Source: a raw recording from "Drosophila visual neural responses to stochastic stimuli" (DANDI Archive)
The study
The authors alter ion channel expression in single neuron types of the fly's motion-detection circuit and ask how the timing of excitatory and inhibitory inputs relates to the speed tuning of motion detection. Mi1 neurons of the medulla give excitatory input to T4, the direction-selective cells for moving light edges.

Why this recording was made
It is one of many from different flies, including controls and flies with other channel manipulations, collected to measure visual responses. This living female expresses the bacterial sodium channel NaChBac and the calcium sensor GCaMP6f (brighter when calcium rises) in Mi1. Two-photon imaging of the optic lobe, 930 nm excitation; one grey fluorescence panel. The clip is a 59.69 s excerpt (195 frames, each averaging 4 raw frames, about 0.31 s apart if the stated 13 Hz is right), with 1 px smoothing and fixed contrast. Stimuli were used in the session, but what was shown during this clip is not stored. Stripes or uniform flicker are probably stray stimulus light; black margins and jumps can come from motion correction. Scale and orientation are not recorded. The clip was not chosen for its content and may be uneventful.

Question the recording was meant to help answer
How does calcium in Mi1 neurons carrying NaChBac change over time during visual stimulation?

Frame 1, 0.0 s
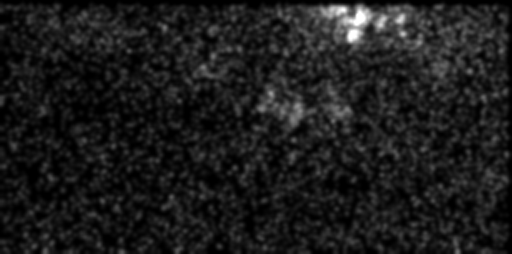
Mi1 neurons repeat once per column of the fly's medulla, so each one reports light from one small patch of visual space. In other work, photoreceptors drive L1, whose glutamate inhibits Mi1. Brightening quiets L1 and releases Mi1 from that inhibition, so Mi1 depolarizes, calcium enters its arbors, and it releases acetylcholine onto T4 dendrites in M10, the deepest layer of the medulla [PMC6845231 for Mi1's ON response and T4 dendrites in M10]. T4 compares this excitation with differently timed inputs from neighbouring columns to detect direction.

Here Mi1 also carries NaChBac, a voltage-gated sodium channel that inactivates slowly. In other neurons it often produces plateaus lasting more than 100 ms, but it can also reduce excitability [PMC12487611]. It could therefore push a normally graded neuron into regenerative events, or weaken it. GCaMP6f reports the calcium that follows, filtered by its own slow decay.

At this moment, signal is concentrated in a tight cluster of compact spots cut by the border of the imaged field, while fainter, patchy clumps lie some distance away. Both are probably Mi1 processes, perhaps arbors in separate medulla layers, though the bright spots could include cell bodies. The rest is close to photon noise. One frame cannot separate high calcium from dense sensor expression or better focus, so the cluster may be active or simply well labelled; changes over time will have to decide.

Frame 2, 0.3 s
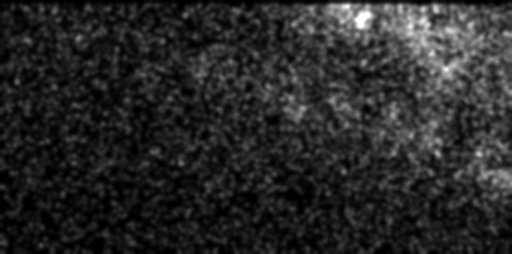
More Mi1 columns probably depolarize together here, adding to those already bright. Within about 0.3 s, a broad signal appears in tissue that was near the noise level, spreading from beside the bright cluster toward the adjacent border of the field, with a separate patch farther along. Calcium entering many arbors, including some above and below the focal plane, would produce both new clumps and haze. The dark tissue beyond the labelled arbors does not brighten, which argues against uniform stray light.

The arbors that were already visible mostly stay where they were. The brightest spot of the cluster remains, although a smaller neighbour disappears, and the distant clumps keep about the same intensity but stand out less. A large sideways shift would have moved them, so none is needed.

A small depth change could still expose new arbors, so the rise is not proof of calcium on its own. In another fly of the same genotype, single columns light up in place this fast, while control arbors hold steady. If the new signal decays over fixed structures, calcium becomes more likely.

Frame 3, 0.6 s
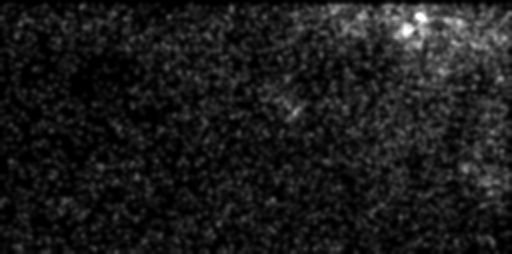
Neighbouring Mi1 columns now diverge, as expected if each has its own calcium event. One column at the field border loses about half its signal or more within one frame, while the arbor beside it brightens further and resolves into two compact spots. These two spots lie where that arbor was already glowing a moment ago, so they are probably not the lost spot displaced. The haze and the oblique tissue beside them fall by roughly half.

The rest of the map stays in place: a faint central process looks sharper against the weaker haze, and the distant patch persists, dimmer. A rigid shift would not dim one column and brighten its neighbour, though tilt or uneven deformation could.

GCaMP6f can lose much of its signal in a few hundred milliseconds if calcium influx stops. A NaChBac plateau would not necessarily be obvious here, because in other neurons such plateaus last upward of 100 ms [PMC12487611] and could fit inside a single frame interval.

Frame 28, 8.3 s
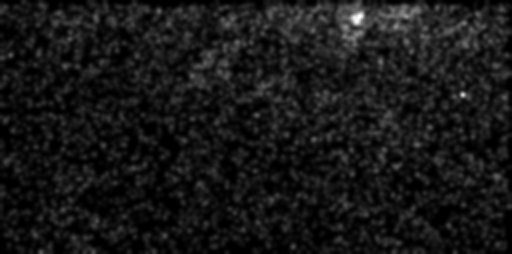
Mi1 columns fire repeated, brief calcium events in this interval, separated by lulls close to noise. After a lull at 1.2 to 1.8 s, two border arbors return strongly at 2.2 to 2.5 s and have faded by 3.1 s. A longer lull follows. At 5.2 s two neighbouring arbors become intense enough to saturate, together with the central patch, and all three lose about half of their gain by 5.5 s while staying in place. That steep rise and slower fall is what calcium entry and GCaMP6f decay would produce.

The combination then changes. At 6.5 s the two arbors flanking the previous brightest one light up while it stays dim. It takes over at 6.8 to 7.1 s, as an oblique, clumpy band, probably a row of Mi1 arbors in one medulla layer, appears with it. At 8.0 s that arbor brightens once more, and it is still bright at 8.3 s as its neighbour fades. Separate columns seem to be recruited at different times.

The brain also moves: a wide margin opens at 2.5 s. A depth change could swap structures too, but it would have to restore the same arbors in the same places each time. No elevation here outlasts about a second.

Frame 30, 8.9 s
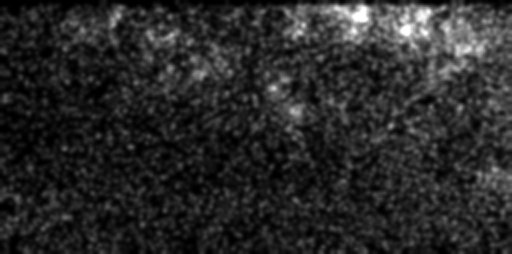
Mi1 arbors brighten across much of the medulla slice within about 0.6 s, probably as more columns depolarize and calcium rises in them. The border arbor that was already bright stays nearly in place throughout, so the brain did not simply slide sideways. Beside it, tissue first brightens as a diffuse wedge, then resolves into distinct clumps as the neighbouring arbors join. The oblique band recovers only in the second step, with two clear clumps near its middle and a new faint patch far from the cluster.

A shared depolarization, possibly amplified by NaChBac, could recruit columns in successive frames like this. The haze rises with the clumps, as it would if out-of-focus arbors were active too, although haze sharpening into clumps also leaves room for a small depth change.

If border arbors and band are layers of the same columns, calcium should rise in both, and by 8.9 s it has. The band's return so soon after fading suggests its earlier dimming was not a lasting loss of signal, but two appearances cannot establish stimulus locking.

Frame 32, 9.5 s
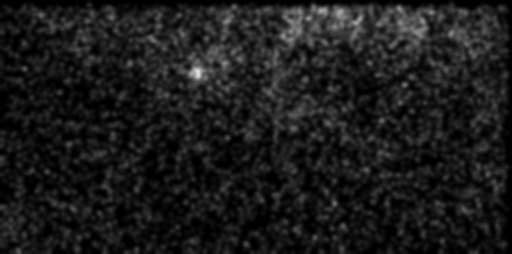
Activity spreads along the band of Mi1 arbors and then most columns decay, leaving one bright a little longer. By 9.2 s the tissue flanking the border cluster has dimmed, but the distant part of the oblique band strengthens sharply, its main patch nearly doubling. Activity therefore moves between columns rather than simply ending.

By 9.5 s the border cluster is a weak haze and the band's two central clumps have lost more than half their signal. One clump farther along the band holds its 9.2 s brightness in the same place while its neighbours fade, and becomes more isolated as they do. A faint, straight line, possibly a neurite running across the layers, also emerges between cluster and band.

The losses happen almost without displacement, so falling calcium fits them well, and GCaMP6f can decay this quickly. The clump that holds its signal for two frames could be a column with prolonged calcium entry, as NaChBac could cause. A small depth change remains possible, and one persistent spot is weak evidence.

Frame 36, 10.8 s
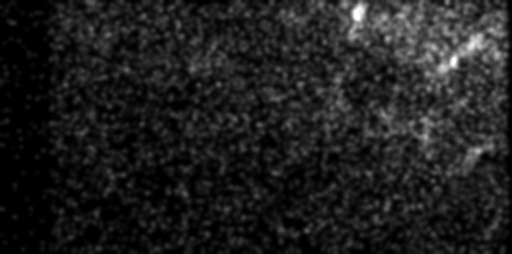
The Mi1 columns fall quiet and then a different set lights up. The clump that outlasted its neighbours at 9.5 s loses about half its signal by 9.8 s, and the faint straight process is lost too, so any prolonged calcium entry in that column lasted well under a second.

Signal stays low through 10.2 s, with a diffuse patch near the cluster's side of the tissue at 10.5 s. By 10.8 s a compact border spot, a sharp oblique streak with a bright bead and fainter fragments across the band appear together. The streak runs across the direction of the band, as Mi1 neurites cross between layers in a control fly, so it is probably a neurite; calcium may be rising along it and in its arbors at once.

A wide empty margin opens in the same frame, so the tissue was displaced and has been realigned. After realignment the border spot sits where an earlier bright arbor stood and the streak lies where the oblique wedge did, so new positions need not be invoked. A synchronous depolarization could brighten GCaMP6f this fast, though a depth change at the moment of movement could contribute.

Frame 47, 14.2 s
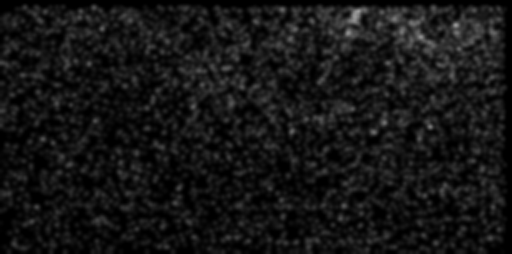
Neighbouring Mi1 columns take turns being bright, and one of them stays up for more than a second. The border arbor active at 10.8 s is still bright at 11.1 s and fading at 11.4 s. The next arbor along then rises, peaks at 12.0 s and dims by 12.3 s, with the oblique streak faintly visible again beside it from 11.7 s. This is one column replacing its neighbour, not a single cluster moving or broadening.

At 12.6 s the first arbor returns, together with a diffuse central patch. The patch has largely gone by 13.5 s, when a clumpy band has appeared, but the border arbor stays bright from 12.6 to 13.5 s, with a brief dip, before it dims in place through 13.8 and 14.2 s.

This roughly 1.2 s elevation is one of the longer ones so far. It could be a NaChBac-supported plateau, several events that GCaMP6f blurs together, or a lasting response to light. Its outline changes and narrow margins open as it fades, so movement adds to the signal, but the position is stable. A control recording would be needed to say that the channel prolonged it.

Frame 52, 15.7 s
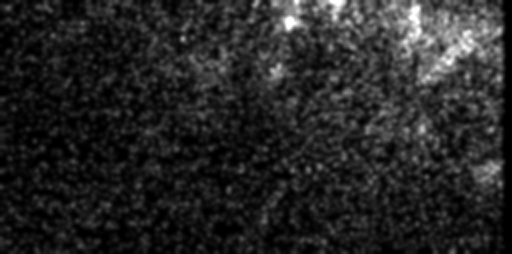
Two neighbouring Mi1 columns give a clear candidate for a calcium transient. Labelled processes sink almost to noise at 14.5 s. By 14.8 s a compact spot and a neighbouring cluster appear at about the spacing they had at 14.2 s, so these are probably the same arbors. They are brightest at 15.1 s and dimmer at 15.4 s, without measurable displacement.

A depolarization shared by these columns and then cleared would produce that fast rise and slower fall. The cluster also resolves into separate spots as a weak distant patch nearly disappears, so a slight tilt cannot be excluded, but it is not needed to explain the time course. The elevation lasts roughly 0.6 to 0.9 s, long enough to include a plateau of a few hundred milliseconds, which this frame rate cannot resolve.

At 15.7 s a third border arbor, an oblique streak and broad haze appear within one frame, while the first arbor continues to fall. The streak is probably a neurite crossing between layers. Different columns rising and falling in the same frame suggest separate calcium events, though part of the change may come from new structures entering focus.

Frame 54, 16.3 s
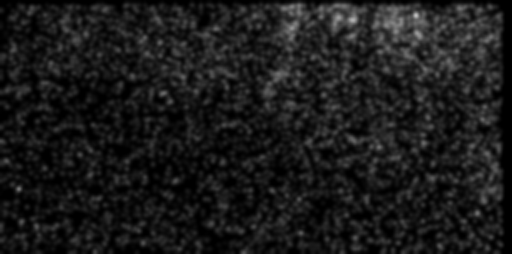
The Mi1 columns that lit up at 15.7 s decay over about 0.6 s, as calcium clears and GCaMP6f releases it. The losses are graded: the newest border arbor falls by nearly a third and then by about half again, while the oblique streak loses half its signal in the first step. By 16.0 s the streak has broken into a few faint beads and the haze around it has dropped, while one spot at the field border stays bright. By 16.3 s that spot has dimmed too, the streak is no longer distinguishable, and only weak patches remain along the border, at nearly the earlier spacing.

The structures move little as they fade, so repolarization after a shared depolarization explains most of this, and columns may repolarize at different times. Some tissue movement is present, since a margin opens and the beads are slightly displaced, so a depth change may add to the loss. Any NaChBac plateau in these columns ended within this interval.

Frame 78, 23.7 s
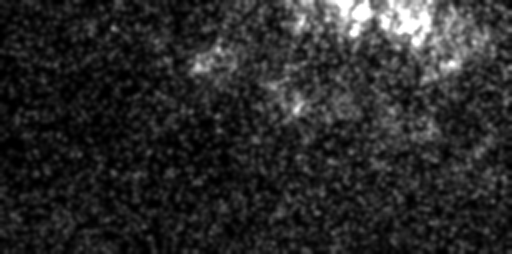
Mi1 columns produce several strong calcium events in this interval, not just the last one. At 18.2 s the border arbors saturate as strongly as they do at 23.7 s, with the central patch, and the brightest one then declines step by step in place: about 70% of its gain remains at 18.5 s, under half at 18.8 s and about a fifth at 19.1 s. A rise within one frame followed by a graded decay is the expected form of a GCaMP6f transient. Shared depolarization across columns, enlarged by NaChBac, could drive it.

Other columns follow separately. The distant patch brightens at 19.1 s as the border arbors fade, one border arbor returns at 19.7 s, and two brighten at 20.6 s.

Activity then stays low from about 21.2 to 23.1 s. At 23.4 s the distant patch begins to recover, and at 23.7 s border arbors, central bead, distant patch and a short streak all brighten, in nearly the arrangement seen at 18.8 s. Movement could sharpen some of them, but it would not explain so orderly a decay after 18.2 s. If 23.7 s is also calcium, brightness should now decay while the arbors stay roughly in place.

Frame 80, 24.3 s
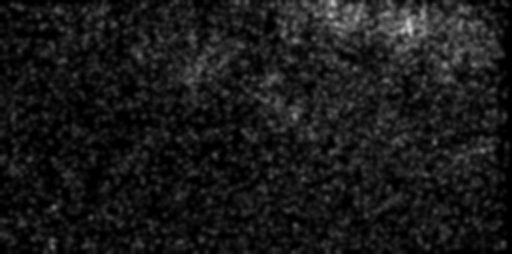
The shared rise in the Mi1 arbors does not last: signal falls across the slice within about 0.6 s. Border arbors, central bead, distant patch and streak all decline together, most of them by roughly half per step, which is how calcium clearing from many columns would look through GCaMP6f. By 24.0 s the saturated clusters have become a few spots in broad haze, and the short streak has lost its sharp outline. By 24.3 s the haze has also dropped, leaving one weak core.

The brain also moves during this fall. At 24.0 s the slice lies displaced sideways and a new margin opens, so part of the blurring is motion within the averaged frame. The central and distant patches fade close to their earlier places nonetheless, so loss of focus is not required, although it may add to the dimming.

Saturation at 23.7 s hides how far the clusters really fell. The brightening was brief, with no plateau lasting seconds; one of a few hundred milliseconds would not be resolved here.

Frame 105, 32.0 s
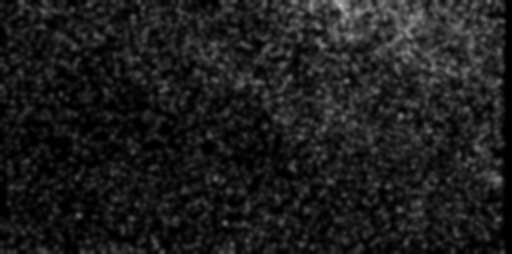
Different groups of Mi1 arbors are active at different times, with several fast rises and slower falls at the same places. The two border arbors rise at 26.5 s, saturate at 26.8 s and fade through 27.1 and 27.4 s without moving, while the distant patch is barely detectable. By 28.3 s almost everything is near noise. At 28.9 s the same two arbors become bright again. By 29.2 s the distant patch and the central process join them, and at 29.5 s these outlast the fading border arbors as a short oblique streak, probably a neurite, brightens. At 31.4 s the border arbors saturate once more and decay to haze by 32.0 s.

Columns viewing different parts of a stimulus could depolarize separately like this, and NaChBac could make each event steeper. A tilting slice could also swap structures, but it would have to return the same arbors to the same places three times with a similar decay each time, so calcium is the better explanation.

Each border event lasts under about a second. The spacing of roughly 2 to 2.5 s between them hints at a rhythm, but three events cannot establish one or link it to a stimulus.

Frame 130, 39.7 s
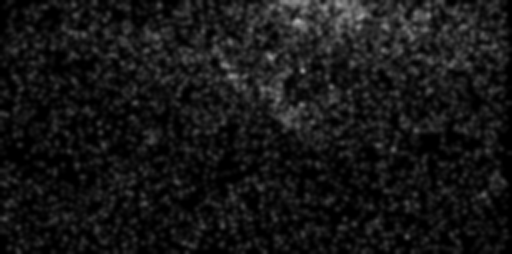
Mi1 columns stay intermittently active throughout this interval, in changing combinations. The oblique streak brightens at 32.3 s, a border arbor at 33.8 s, and at 34.8 s the border row, central clump, distant patch and far patch rise together as a shared depolarization would predict. The border arbors then decay while the distant patch holds until 35.4 s. After a lull, one border arbor saturates at 36.9 s with the hazy oblique wedge beside it, and by 37.2 s both are falling.

By 38.5 s two neighbouring border arbors emerge and brighten further at 38.8 s. The pattern then spreads to the central clump at 39.1 s. By 39.7 s only haze and a weak spot remain at the border, with a faint oblique band, probably a row of arbors, farther into the tissue.

If band and border spots are layers of the same Mi1 columns, depolarization should reach both nearly together, as at 34.8 s; their occasional separation suggests different columns or a change in focus. The tissue certainly moves, with wide margins at 37.2 and 39.4 s, so some losses may be displaced arbors. No elevation lasts more than about a second, and low signal need not mean low calcium where the arbors are out of focus.

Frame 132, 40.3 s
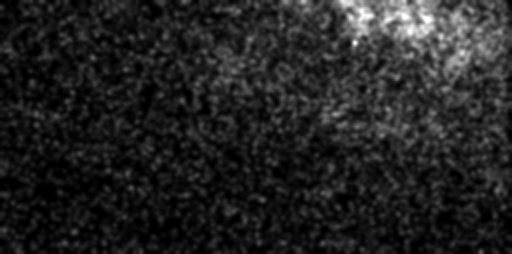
Mi1 columns at the border of the field brighten in two steps over 0.6 s, probably because calcium rises in several of them together. By 40.0 s the oblique band of probable arbors has broken up into faint patches, the border haze has strengthened, and a short streak has appeared beside it. Because the field was displaced just before, some of this first step may be realignment of the tissue.

From 40.0 to 40.3 s the border arbors and the streak gain about half again in brightness with no measurable displacement, and the haze grows into bright clumps. A patch farther along the tissue stays about as bright as it was, so the slice has not simply tilted toward one side. Depolarization of these columns, enlarged by NaChBac, could raise GCaMP6f fluorescence this way, and the streak, probably a neurite crossing between layers, brightens with its arbors.

Some sharpening of the clumps keeps a small depth change possible. A calcium plateau would have to keep these arbors bright while they stay sharp and still; a single frame of high signal cannot show that.

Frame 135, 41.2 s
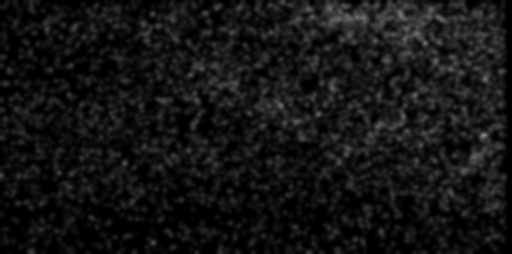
The Mi1 arbors at the field border do not hold their brightness, and their fall looks like calcium clearing after a brief event. By 40.6 s both border clumps and the streak beside them have lost more than half of their gain but lie within a few per cent of a column spacing of where they were. GCaMP6f could lose this much of its signal in 0.3 s only if calcium influx stopped quickly, so the columns probably repolarized soon after 40.3 s.

The haze drops as well, as it would if out-of-focus arbors repolarized with them. By 40.9 s the clumps have merged into diffuse haze and the streak is no longer distinct; at such low signal, weak arbors look blurred even in focus, although a narrow margin shows that the tissue also shifts slightly. By 41.2 s only weak border haze and faint patches farther in remain.

There is no sign of a plateau lasting beyond about a frame. In other neurons NaChBac plateaus can be only a few hundred milliseconds or shorter [PMC12487611], so a brief one inside this event cannot be excluded.

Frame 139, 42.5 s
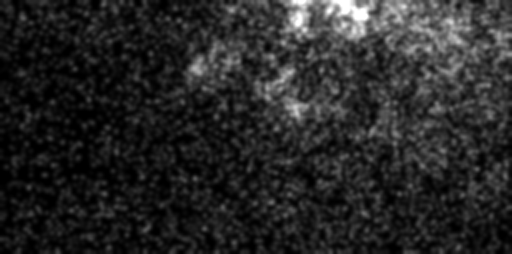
Activity passes between neighbouring Mi1 columns and ends with several groups bright together. One compact arbor emerges at the field border at 41.5 s. By 41.8 s the next arbor and a short oblique streak join it, and at 42.2 s the first arbor has dimmed while the second and the streak remain as broad haze.

In the next 0.3 s, the first arbor returns to saturation and a third, on its other side, brightens about fivefold, while a central group of clumps and a more distant patch appear. The first arbor sits where it did at 41.8 s and the overall alignment is unchanged, so these are probably not the earlier pair displaced along the border; a neighbouring column has been recruited. The central group lies directly below the new arbor, as another layer of the same column would, and rises with it.

A shared depolarization, enlarged by NaChBac, explains this joint brightening well. Haze also rises between the groups, probably from out-of-focus active arbors. A depth change could contribute, and one bright frame cannot reveal a plateau.

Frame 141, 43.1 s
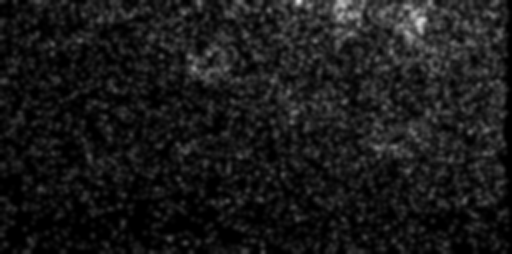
The active Mi1 columns part company within about 0.3 s, each following its own time course in place. By 42.8 s the two saturated border arbors have lost much of their signal, the central group has lost more than a third, and a third arbor farther along the border has instead brightened to become the strongest structure. By 43.1 s that one is fading too, and the central group is almost lost. The distant patch falls more slowly and remains recognizable.

The whole map shifts by almost nothing, so one column repolarizing while its neighbour depolarizes is a simple explanation. The columns view adjacent patches of visual space and could meet a stimulus at different times, or NaChBac could trigger them separately. A tilt could also favour one side of the slice, and a narrow margin shows some movement, but neither is needed.

Saturation at 42.5 s hides how far the brightest cluster fell. The central group and the two border arbors decay within about 0.6 s, so no longer plateau is visible in them.

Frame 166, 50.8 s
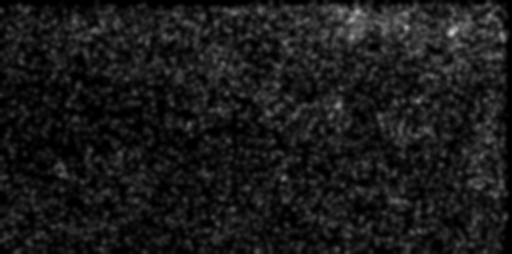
Mi1 columns go on brightening in changing combinations at fixed places. A border pair and the oblique wedge are active at 43.7 s and near noise by 44.3 s. The pair returns faintly at 45.5 s, saturates at 45.8 s without the distant patch and halves by 46.2 s.

At 46.5 s the border arbors saturate again and many others join, including the streak and a short, curved row of probable arbors farther in. By 46.8 s this is already fading, except that one border arbor and the row's near end persist. The distant patch stays dark, so this event did not reach its columns.

After a lull to about 48.6 s, the distant patch and streak brighten first, at 48.9 s, and the border arbors saturate with them at 49.2 s. They dim at 49.5 s. One border arbor then stays at least moderately bright until 50.5 s, roughly 1.5 s in all, before fading at 50.8 s. This longer elevation could be a NaChBac-supported plateau or several merged responses.

Separate visual inputs, or NaChBac-driven events in separate columns, could recruit these groups. Refocusing could add swaps, but the arbors keep returning to the same places.

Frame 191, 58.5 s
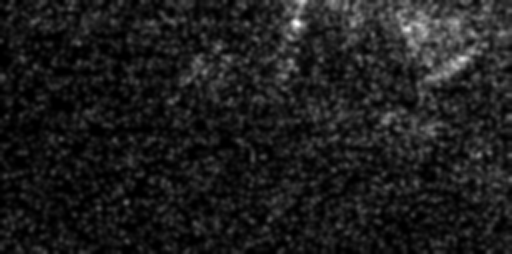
Mi1 arbors at the field border rise and fade several times, as brief calcium events would, on a brain that also moves. Two arbors and the oblique streak brighten at 51.4 s, the distant patch joins at 51.7 s, and only two spots in broad haze remain by 52.0 s. The pair saturates again at 52.9 s and has largely faded by 53.5 s. After near-noise signal at 54.8 s it returns at 55.4 s, peaks at 55.7 s and is already falling at 56.0 s, when a wide margin opens. From 56.3 to 57.2 s only faint signal remains; some arbors may have slipped beyond the field border then.

Activity next passes along the row: one arbor at 57.5 s, its neighbour at 57.8 s, and a third on the other side by 58.2 s. Part of this may be movement, since a very wide margin opens at 57.5 s.

At 58.5 s a sharp oblique streak, probably a neurite, borders a wedge of haze, while a beaded process and fainter patches farther in are also visible. Depolarization could brighten all of these along their columns. No elevation lasts beyond about a second; a calcium-insensitive marker in the same neurons would separate the remaining effect of movement.

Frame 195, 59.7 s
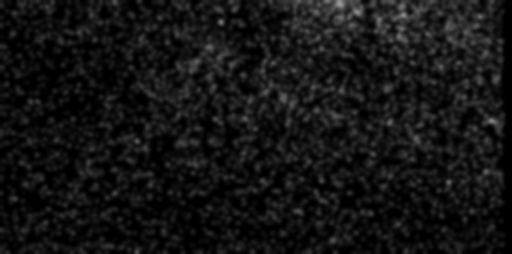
The last Mi1 events rise and decay in turn, and the clip ends in another lull. By 58.8 s the beaded process has faded and a curved, displaced arc replaces the straight streak. It could be the same neurite distorted by movement during the scan, or a different one, but calcium alone would not bend it, so the brain is certainly moving here. The distant patch doubles in brightness in that same step.

That patch then fades to 59.7 s, nearly in place, as calcium clearing after a depolarization would. A central patch emerges at 59.1 s, peaks at 59.4 s and is almost lost 0.3 s later, while the border haze falls and a margin opens. Because the central patch rises as the distant one falls, the two probably belong to different columns responding at different times, although a tilt could contribute to the swap.

No plateau lasting more than about a second is visible, though brief or out-of-focus ones cannot be excluded.

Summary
Mi1 neurons repeat column by column through the medulla. In other work, brightening releases them from L1 inhibition; they depolarize, calcium enters their arbors, and they excite T4. NaChBac could enlarge or prolong that depolarization, and GCaMP6f reports the resulting calcium after its own delay.

Here, probable Mi1 arbors at the field border, in a central patch and in a more distant patch brighten and fade throughout the minute, in changing combinations but at the same places. Two border arbors saturate at 5.2 s. The strongest events are at 18.2 and 23.7 s; at 18.2 s the arbors decay step by step in place. Border arbors brighten alone at 26.8 s, with distant and central structures at 29.2 s, and broadly at 34.8, 42.5, 46.5 and 49.2 s. Neighbouring columns often take turns, as at 12.0 to 12.6 s and 42.5 to 42.8 s. Signal typically rises within one or two frames and falls over two or three. These are probably calcium transients in single columns or groups of columns. The brain also moves, which adds displacement, blur and some losses. The clip ends near noise at 59.7 s.

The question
The movie answers this in part. Calcium in these Mi1 neurons probably changes as repeated, brief, column-specific events, most lasting 0.3 to 0.9 s. Two findings favour calcium over movement. Rises are consistently steeper than falls, whereas slipping in and out of focus should on average be symmetric. After peaks, the map of arbors stays within a few pixels in 23 of 25 cases while it dims. One other fly of the same genotype, with little sideways movement, shows the same asymmetric flashes in place; another NaChBac fly and two control flies, one of them moving, show no clear asymmetry. The longest elevations in one border arbor last about 1.5 s (from 8.0, 12.6 and 49.2 s), so no plateau of many seconds is visible, but plateaus of a few hundred milliseconds could lie within each event. An abrupt movement followed by slow recovery could imitate part of this. Stimulus times are not stored, so evoked and spontaneous events cannot be told apart. With so few flies, an effect of NaChBac is suggested, not established.

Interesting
First, columns light up almost from the noise level and fade within a second, rather than glowing steadily as control arbors do. NaChBac may turn a graded neuron into one that fires regenerative events; it may also lower resting calcium or excitability, since it reduces excitability in other fly neurons [PMC12487611]. Sensor expression and depth could differ too. Confidence is moderate for the events and low for the cause. Voltage imaging or patch recording in darkness would test for spontaneous NaChBac potentials.

Second, neighbouring columns brighten separately, while a border arbor and the central clumps nearest to it tend to brighten together. They are probably layers of one column, so the unit of activity may be the single Mi1 cell. Confidence is low to moderate. Sparse labelling and localized flashes would test it.

Third, the border arbors tend to return about every 2.7 s, though only weakly regularly and not in the whole-field signal. A repeating stimulus, recovery of NaChBac from inactivation, or rhythmic movement could set this pace. Confidence is low. Stimulus records, recordings in darkness and behaviour video would distinguish these, and a calcium-insensitive marker would remove the remaining effect of movement.

